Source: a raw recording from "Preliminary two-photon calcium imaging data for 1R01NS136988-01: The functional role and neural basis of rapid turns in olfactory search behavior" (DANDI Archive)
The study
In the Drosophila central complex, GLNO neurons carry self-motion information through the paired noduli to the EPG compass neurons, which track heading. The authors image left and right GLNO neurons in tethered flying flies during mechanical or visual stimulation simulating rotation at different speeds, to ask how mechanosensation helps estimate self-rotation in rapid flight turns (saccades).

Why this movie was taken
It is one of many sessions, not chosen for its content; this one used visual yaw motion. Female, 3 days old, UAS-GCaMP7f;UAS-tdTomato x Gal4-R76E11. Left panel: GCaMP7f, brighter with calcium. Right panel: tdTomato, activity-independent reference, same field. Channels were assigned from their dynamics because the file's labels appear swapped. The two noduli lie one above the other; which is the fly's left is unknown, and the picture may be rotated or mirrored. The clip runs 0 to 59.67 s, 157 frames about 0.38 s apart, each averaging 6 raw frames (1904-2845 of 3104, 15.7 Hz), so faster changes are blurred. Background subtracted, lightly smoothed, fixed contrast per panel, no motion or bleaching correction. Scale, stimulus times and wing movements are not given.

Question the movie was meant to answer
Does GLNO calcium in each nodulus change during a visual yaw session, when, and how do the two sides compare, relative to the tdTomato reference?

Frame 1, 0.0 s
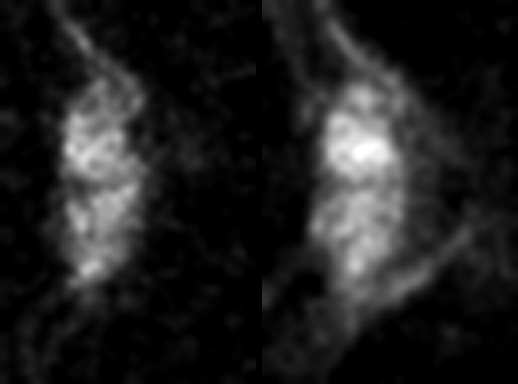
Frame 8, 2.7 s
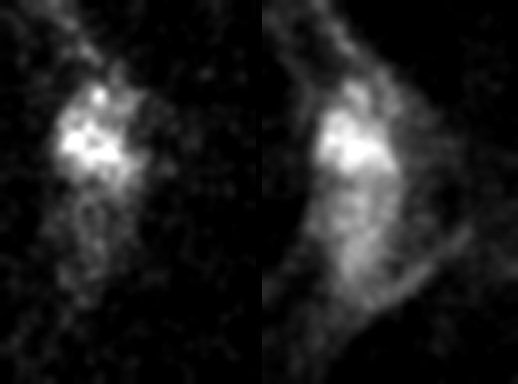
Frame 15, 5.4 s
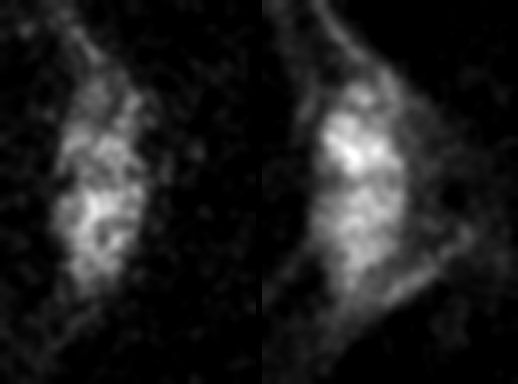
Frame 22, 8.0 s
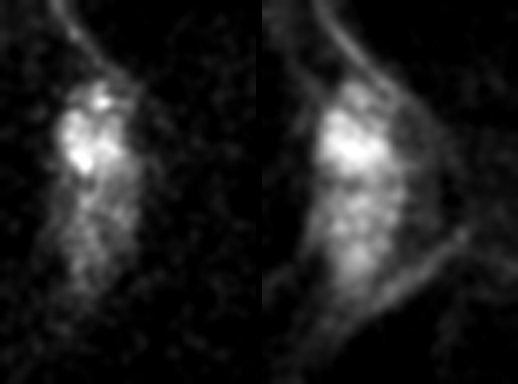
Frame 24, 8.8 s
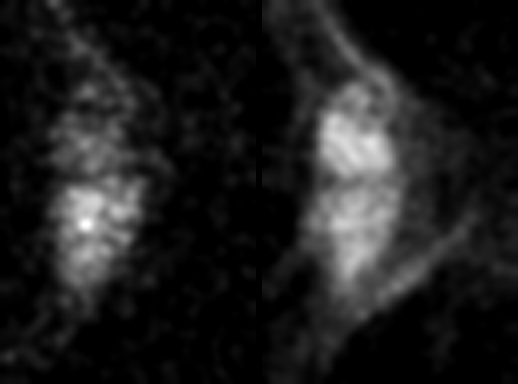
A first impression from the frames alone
A structured reversal sequence repeats about every 12.6 s. GLNO calcium does not simply alternate. Each run has a lower-side bias, a brief upper lead (near 8, 21, 33.5, 45 and 58 s), a second lower-side bias and, in the four runs seen whole, an upper-side bias of six to eight seconds. The tdTomato channel changes far less and keeps favouring the upper nodulus. The regularity suggests drive locked to a repeating visual sequence. The unequal episode lengths could reflect the stimulus or unequal left-right responses. The source remains unassigned because stimulus and wing records are missing here.

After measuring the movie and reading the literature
Fly turn-sensing neurons follow a shared 12.6-second cycle
In a fly imaged during a visual-rotation session, calcium in turn-sensing neurons of the two noduli see-sawed in a patterned cycle of about 12.6 seconds, and all four flies from visual sessions shared a common clock phase as a group, whereas the one mechanically stimulated fly did not; the stimulus record itself was not available.

The test that would settle the cause, alignment to stimulus and wing records, cannot be run: neither is available.

GLNO neurons are thought to bring self-motion signals to the noduli, where they contact the P-EN cells that shift the fly's compass. Here the two noduli behave as a push-pull pair: when one brightens the other dims (r = -0.71, no measurable lag). The first reader's repeating pattern is real. The side difference recurs at about 12.6 s, with autocorrelation peaks at 12.6, 25.3 and 37.5 s, and shuffling the episodes seldom gives such order (p = 0.0015). The four-part sequence is visible, but only 3 of 5 brief upper leads are sharp.

The edges differ. Starts of the second lower and the long upper phases (9 edges) keep the clock within about 0.15 s; the other 10 wander by 0.5-0.65 s. The contrast survives threshold changes and correction for choosing it afterwards (about p = 0.004), but it is one movie of one fly.

What sets the clock? Each clip's start frame is known, so movies can be placed on their own recording clocks. In 4 of 4 visual flies the side difference is predicted by the other flies' template (mean r = 0.54, p = 0.001; p = 0.0033 with period scanned from 6 to 20 s). The three other flies agree even without this one (p = 0.011). In the 1 mechanosensory movie it is absent (r = 0.06). Animals should not share clock phase spontaneously, so a common visual sequence begun with imaging is inferred.

Evidence against strict locking is real. Alone, only 1 of 4 other visual movies is significantly periodic; two sessions of one fly agree at only 0.14 on the same clock; the full sequence repeats in 0 of 4, only the trough and long upper phase being shared. A 25 s cycle fits almost as well.

Processing is unlikely to produce this. Averaging six frames blurs events under 0.4 s and limits edge timing, but cannot make a 12.6 s cycle. The clip is a 60 s excerpt holding under five cycles; different excerpts aligning by absolute time argues against selection. Motion, focus and common light do not explain opposite changes. The tdTomato panel is not a clean reference: it follows GCaMP at r = 0.95 and changes as much in raw units. Dividing by it keeps the locking.

Whether GLNO report the scene or the steering it evokes is untested. Turn-direction signals in the noduli are known for P-EN cells in walking flies and for locust columnar neurons, so this is mainly an expected response, in an upstream cell type during flight sessions. The loose edges deserve testing against the missing records.

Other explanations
1. Spontaneous or steering-driven alternation with accidental regularity. For: loose edges, uneven single-movie periodicity, sub-21 sessions matching at only 0.14. Against: shuffle p = 0.0015 and shared phase in 4 of 4 flies (p = 0.001). About 6% as sole cause.
2. Stimulus-evoked steering (efference or body feedback) rather than vision. Untestable here; fits the locking equally well. About 45% that it contributes substantially.
3. Common instrument or light periodicity. For: it would share clock phase. Against: noduli move oppositely and each tract follows its own nodulus (r 0.68, 0.56); absent in the mechanosensory movie. About 3%.
4. Motion or focus. Against: shifts plus trend under 1%, sharpness r = -0.01. About 1%.
5. True period 25 s with two unequal halves. Group scan 0.567 at 25.0 against 0.572 at 12.46 s; main autocorrelation is higher at 25 s (0.72 against 0.62). Not excluded with under five cycles; about 25%. It would still be a shared sequence.

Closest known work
Nearest opened: PMC5440168 (passages): P-EN neurons, the targets of GLNO, show left/right noduli calcium correlated with angular velocity. Same: paired noduli, reciprocal turn signal. Differs: P-EN, walking, darkness in the passages read. Left as new: a clock-locked push-pull time course in GLNO in flight sessions.
PMC10175609 (opened, passages): locust columnar noduli neurons tuned to simulated yaw; GLNO/TN proposed as asymmetric input. Differs: species, electrophysiology, not GLNO.
PMC9477501 (opened, passages): connectome, GLNO to PEN, self-motion hypothesis; no recordings.
PMC7793622 and PMC10705278 (opened, passages): sister LNa/LNOa inputs, calcium tuned to airflow direction. Different cell and modality.
PMC10881393 (opened): no match for GLNO or noduli.
Memory only, not found: a preprint on visuomotor competition and the fly compass that may already report GLNO visual yaw responses.

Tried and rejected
- Exact 2*pi-based period: 12.57 s fits, but the group peak is broad (about 12.4-12.6 s); not claimed.
- One nodulus leading: zero lag is deepest in 6 of 6 movies.
- Motion, drift or focus as cause: rejected.
- Mechanosensory movie on the same cycle: r = 0.06; its 19 s period is not significant (p = 0.26).
- The group of four did not fail when the mechanosensory movie replaced one fly (p 0.001-0.019): the other three carry it, so that swap is not a negative control by itself; the low r of the mechanosensory movie is.
- Full four-part motif in other flies: not found.
- tdTomato as a clean control: rejected. Dividing by it does not remove the locking (p = 0.0007).
- Single-movie periodicity in sub-30 and the two sub-21 movies: not significant.
- Earlier random-phase p = 0.0002: replaced by the per-fly value 0.001.

